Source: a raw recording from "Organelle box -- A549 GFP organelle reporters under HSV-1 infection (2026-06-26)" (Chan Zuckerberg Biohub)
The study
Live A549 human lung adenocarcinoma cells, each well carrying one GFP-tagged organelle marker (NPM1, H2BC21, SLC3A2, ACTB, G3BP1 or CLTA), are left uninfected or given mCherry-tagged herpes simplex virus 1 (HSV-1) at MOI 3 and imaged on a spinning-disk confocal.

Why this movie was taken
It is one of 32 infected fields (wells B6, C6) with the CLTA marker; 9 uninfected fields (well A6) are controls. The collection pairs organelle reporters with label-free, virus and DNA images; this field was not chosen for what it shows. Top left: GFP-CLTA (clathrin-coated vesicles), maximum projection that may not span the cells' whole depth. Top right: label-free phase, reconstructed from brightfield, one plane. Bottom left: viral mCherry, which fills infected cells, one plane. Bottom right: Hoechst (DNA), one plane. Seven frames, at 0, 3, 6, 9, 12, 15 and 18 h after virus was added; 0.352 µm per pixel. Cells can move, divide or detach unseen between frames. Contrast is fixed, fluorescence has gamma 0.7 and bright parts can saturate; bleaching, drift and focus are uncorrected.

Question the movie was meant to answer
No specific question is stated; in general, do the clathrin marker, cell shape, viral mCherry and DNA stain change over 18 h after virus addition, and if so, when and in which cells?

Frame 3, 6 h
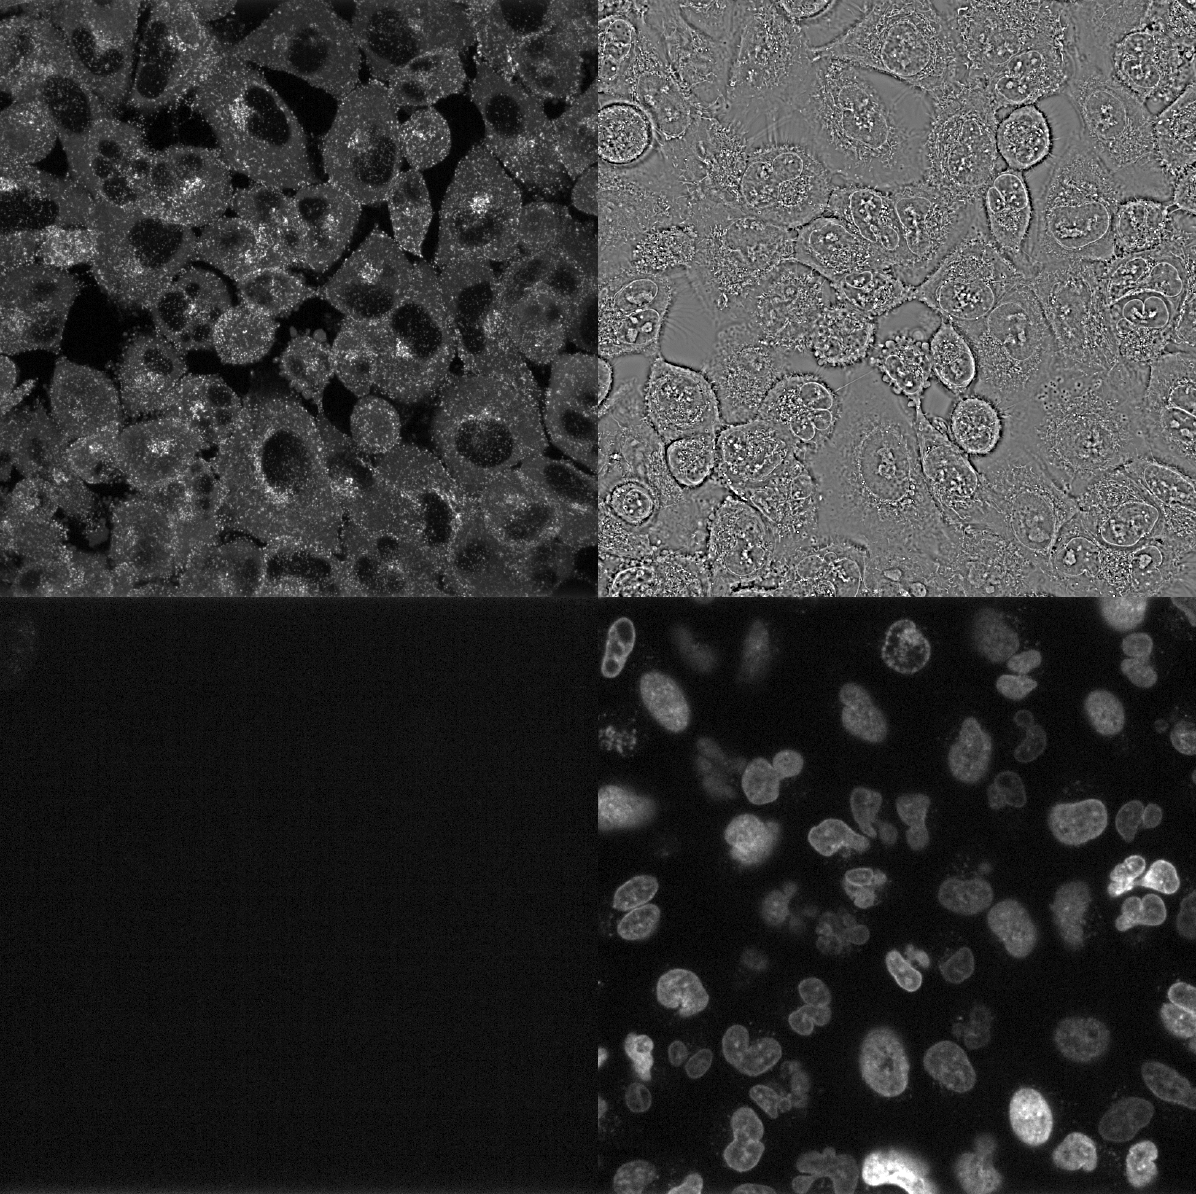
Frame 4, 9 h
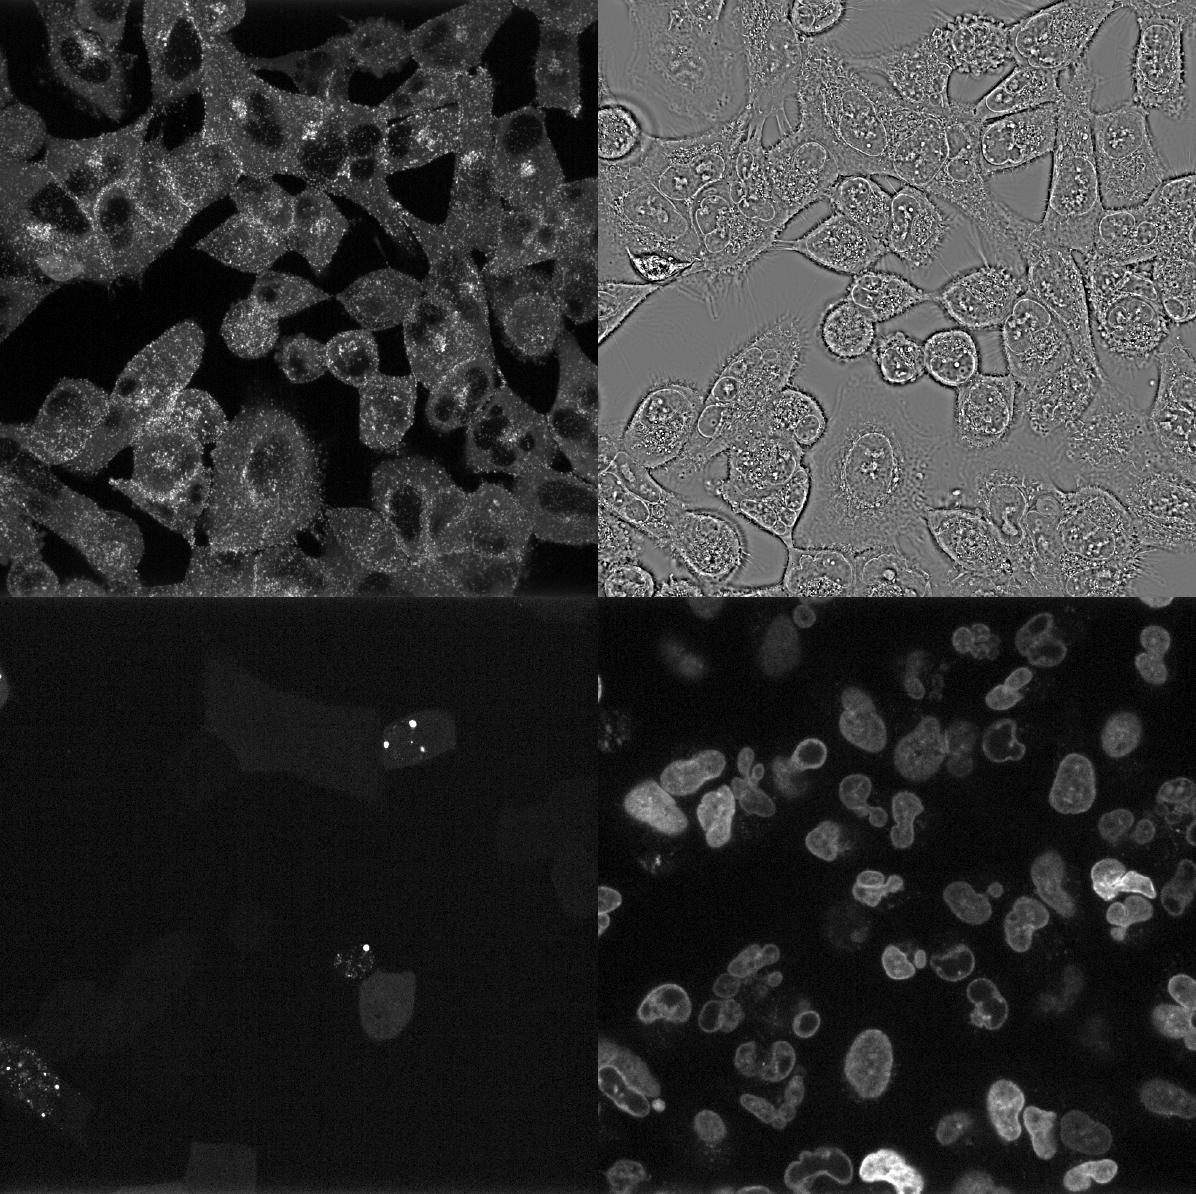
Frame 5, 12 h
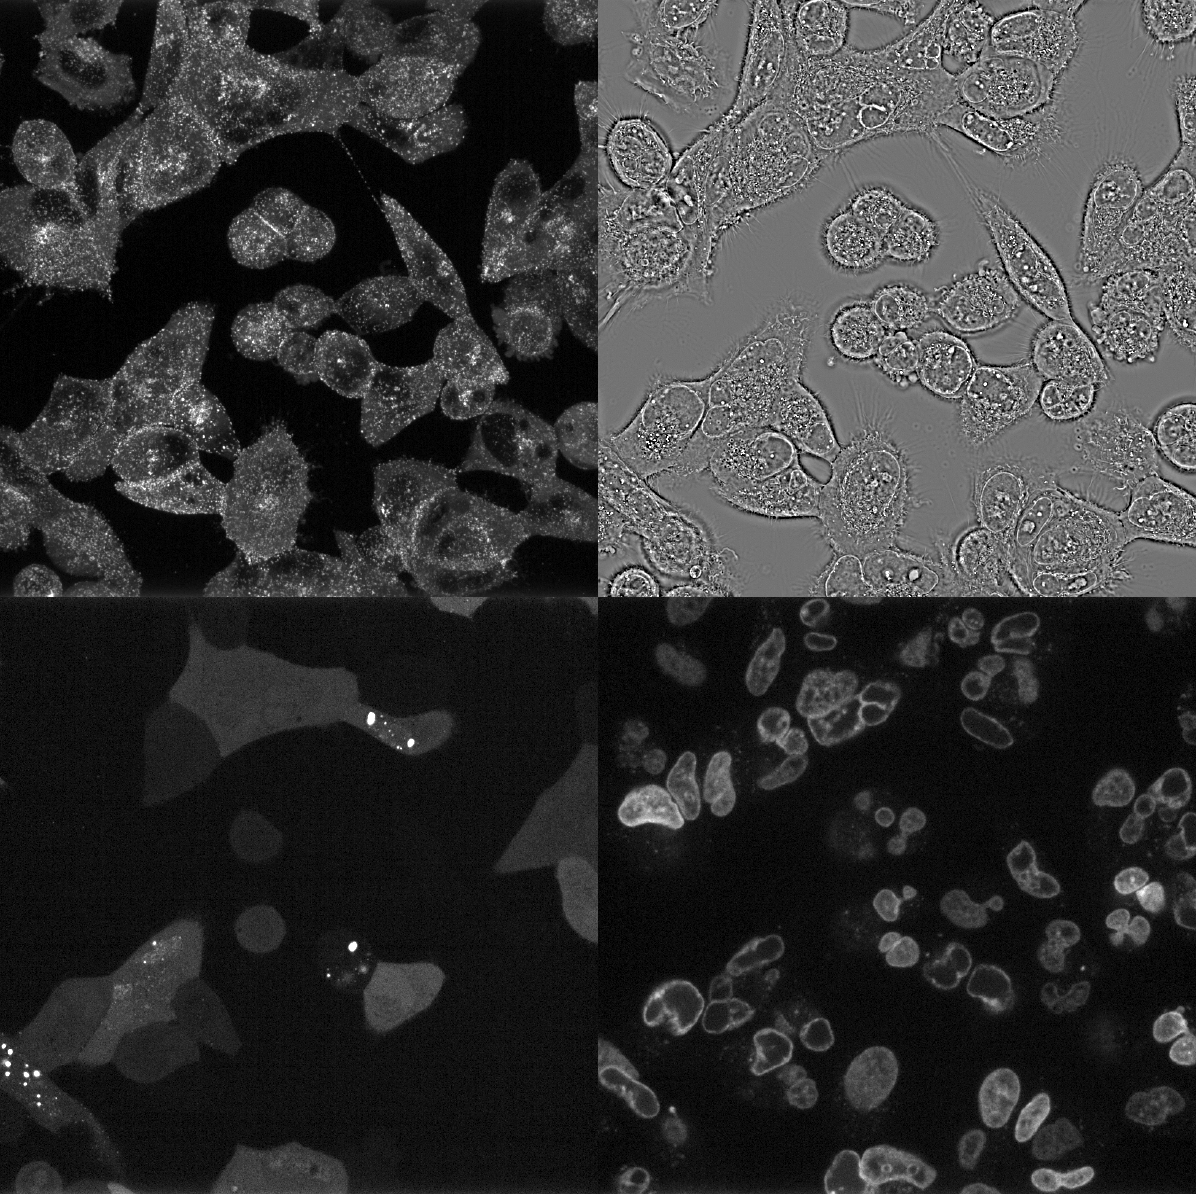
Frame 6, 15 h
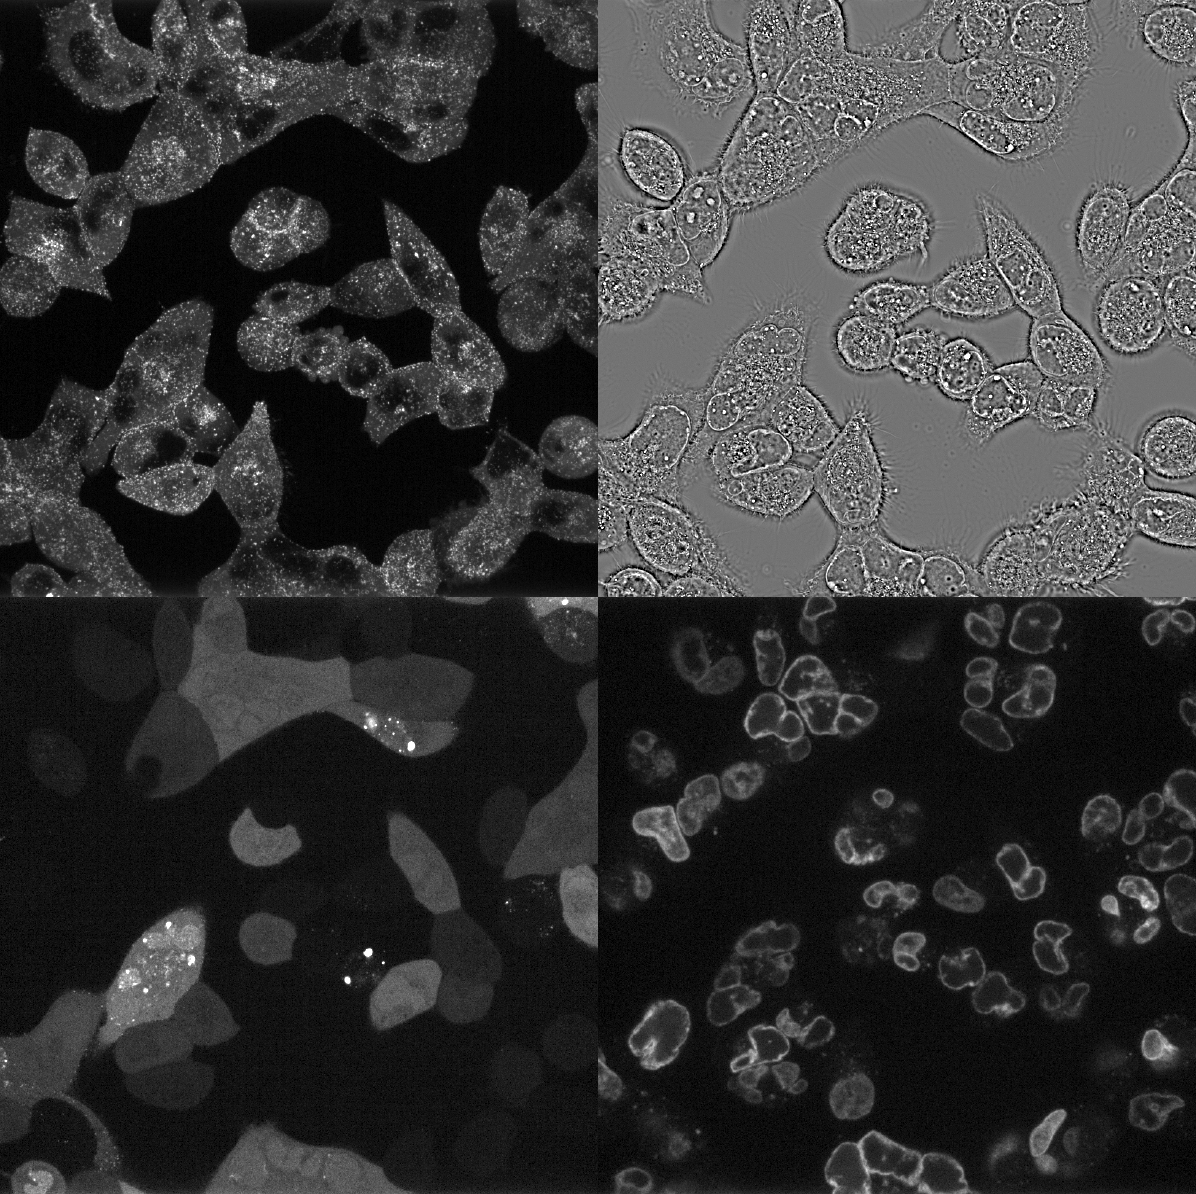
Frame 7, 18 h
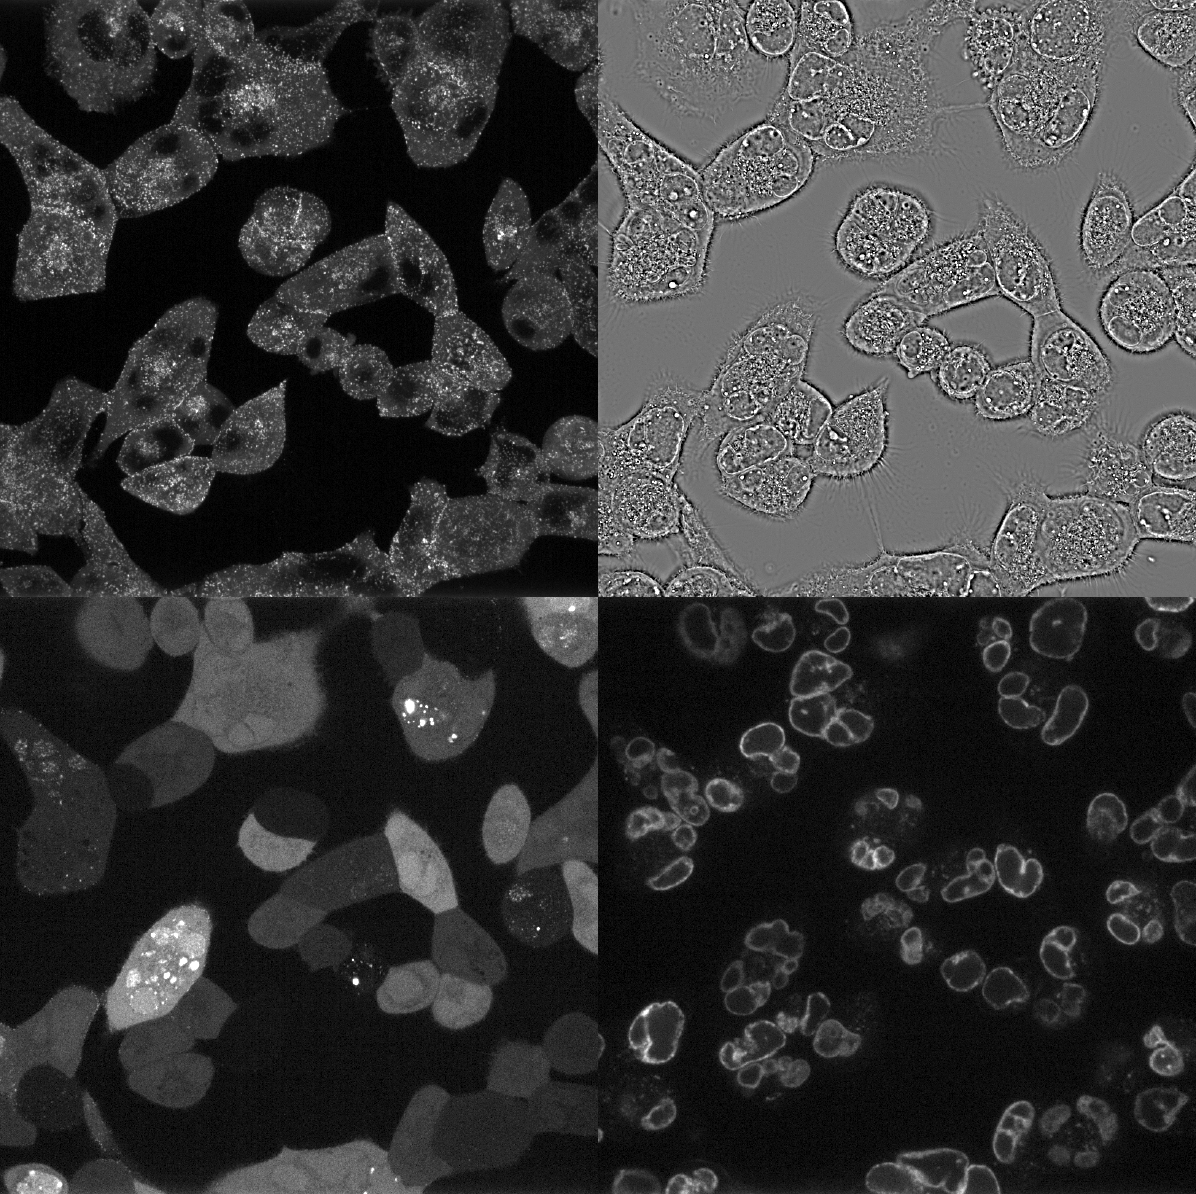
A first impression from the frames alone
Nuclei sharing one cytoplasm remodel their chromatin at different times. Frames: this cell already carries diffuse mCherry at 9 h while its nuclei are still filled and mottled. By 12 h some nuclei are hollow but one is still mottled, and that one becomes hollow only by 15 h. Known: HSV-1 replication compartments push host chromatin to the nuclear rim. Inference: these nuclei share cytosol, tegument and viral proteins, so the lag probably arises in each nucleus, for example from the number of genomes delivered, genome silencing or local chromatin state. This would be a natural test separating nuclear from whole-cell causes of asynchronous infection. The single Hoechst plane and uncertain cell boundaries are the main weaknesses.

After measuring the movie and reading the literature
Fused infected cell: nuclei hollow out unevenly
In one herpes-infected giant cell, one nucleus cleared its centre of DNA about one frame (3 h) later than its neighbours, but it had lain in a separate cell until at least 6 h, so the lag may simply reflect the cells' separate infection histories.

What these data cannot show comes first: no viral genome, entry time or membrane is labelled, and Hoechst is one plane. The cause of the lag is therefore untested.

Herpes simplex replication pushes host DNA to the nuclear rim, so a filled nucleus becomes hollow. The first reader saw nuclei in one giant cell doing this at different times and argued that, since they share cytoplasm, the cause must lie in each nucleus.

The timing difference is seen, in this one cell. At 9 h one flat patch of viral mCherry covers the nuclei. By 12 h the large right nucleus and two small ones are hollow (core/rim 0.48, 0.41, 0.29) while the left is mottled (0.79). At 15 h the left reaches 0.49. Two uninfected fields have no nuclei below 0.6; four infected fields reach 30-47%.

The shared history is not there. At 6 h the left and right nuclei lie in different cells: 12 of 15 lines between them cross dark background. By 9 h mCherry differs by 1.3% across the join, a match found within 6% in only 6 of 346 region pairs. So fusion between 6 and 9 h is a strong inference. The nuclei could have received different genomes at different times before it. Single infected cells are known to differ by more than 3 h in onset, so a lag of about one frame needs nothing new.

Some measurements go the other way. The two nuclei were alike at 6 h, and the left was slightly ahead at 9 h (1.00 v 1.14), so its later lag was not visible before fusion. Clathrin levels did not even out in this cell (71 v 56 at 9 h). The one founder that seemed ahead before fusion, in C_6_8, was so by texture only, not by core/rim.

Elsewhere, each of three other infected movies has at least one mixed cell, but a rough count gives about 10 mixed, 8 uniform and 5 unclear multinucleate areas, and in C_6_13 most were uniform. In C_6_13 one nucleus stayed filled from 9 to 18 h beside a hollowed partner; it may lack an active genome, resist, or be hollow in another plane. Projection is not the issue for DNA, since it is a single slice; slicing is, and it keeps about 10% of the probability.

Chromatin displacement, staggered infection and virus-driven fusion are known. What is left is the description of out-of-step nuclei within an HSV-1 syncytium, which follows from them. A decisive test needs frequent z-stacks, a membrane marker and labelled genomes, comparing nuclei of pre-existing binucleate cells with nuclei joined by fusion.

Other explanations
1. Nucleus-intrinsic cause despite shared cytosol (first reader). About 25%. For: L and R diverge after 9 h, when already sharing mCherry, and not in the order seen at 9 h. In C_6_13 cell B (1 cell) one nucleus stayed filled through 18 h (0.89, 0.91, 0.98, 1.00) beside a hollowed partner (0.40-0.50). Against: sharing began after 6 h, so genome number and entry time per nucleus were set by the founder cell. Not separable here.

2. An uninfected founder recruited by fusion and infected later. A special case of the leading explanation; needs labelled genomes; untested.

3. Single-plane or focus effect. About 10%. Hoechst is one slice, so a filled nucleus can hide a hollow one in another plane, and Hoechst stacks do not exist in the record. Against: large section area, gradual voids, similar cells in 3 of 3 other movies.

4. Separate cells with equal mCherry. About 5%. Chance agreement is about 6 of 346 pairs.

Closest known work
Nearest: PMC5671993 (passages read). Onset of mCherry differs between infected cells by more than 3 h at MOI 5, and the authors favour events in the nucleus. Same scale of spread, but between cells, not between nuclei of one cell. Left as new: only the description of out-of-step nuclei within HSV-1 syncytia.

PMC6832731 (passages read): live Hoechst and ICP4 imaging; replication compartments expand while chromatin moves to the rim. Same nuclear change; no syncytia in the passages read.

PMC5161387 (passages read): expression correlates with number of genomes initiating infection, between cells.

PMC5962101 (passages read): WT HSV-1 forms syncytia with salubrinal; gB-syn mutants prefer uninfected partners, gK-syn and salubrinal-treated cells prefer infected ones. Nuclei counted, not staged.

PMC10535440 (passages read): UL24 syncytial plaques; no nuclear staging in the passages read.

PMC7948757 and PMC6570482 (passages read): asynchronous stages among single cells, the latter also using A549.

No paper found that stages nuclei within an HSV-1 syncytium; older literature outside PubMed Central was not searchable.

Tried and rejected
Automated segmentation merged touching nuclei in the syncytium, so hand outlines were used. Ellipse outlines in other movies were rough: several core/rim values are unusable (A lag2 at 12 h, D lead at 6 h), so the 75th-percentile rim ratio or CV was used; by that ratio C lead (0.61) is only moderately hollow and D lead at 6 h (1.15) not hollow. GFP level as a mixing marker was uninformative or contrary in the main cell (61.5/59 to 71/56) and weak in D (47/54 to 43/46). Same-founder v different-founder comparison: not possible. Founders in other movies: not tracked individually. Fusion in controls: not measured. The mixed/uniform count was by eye and not blinded.

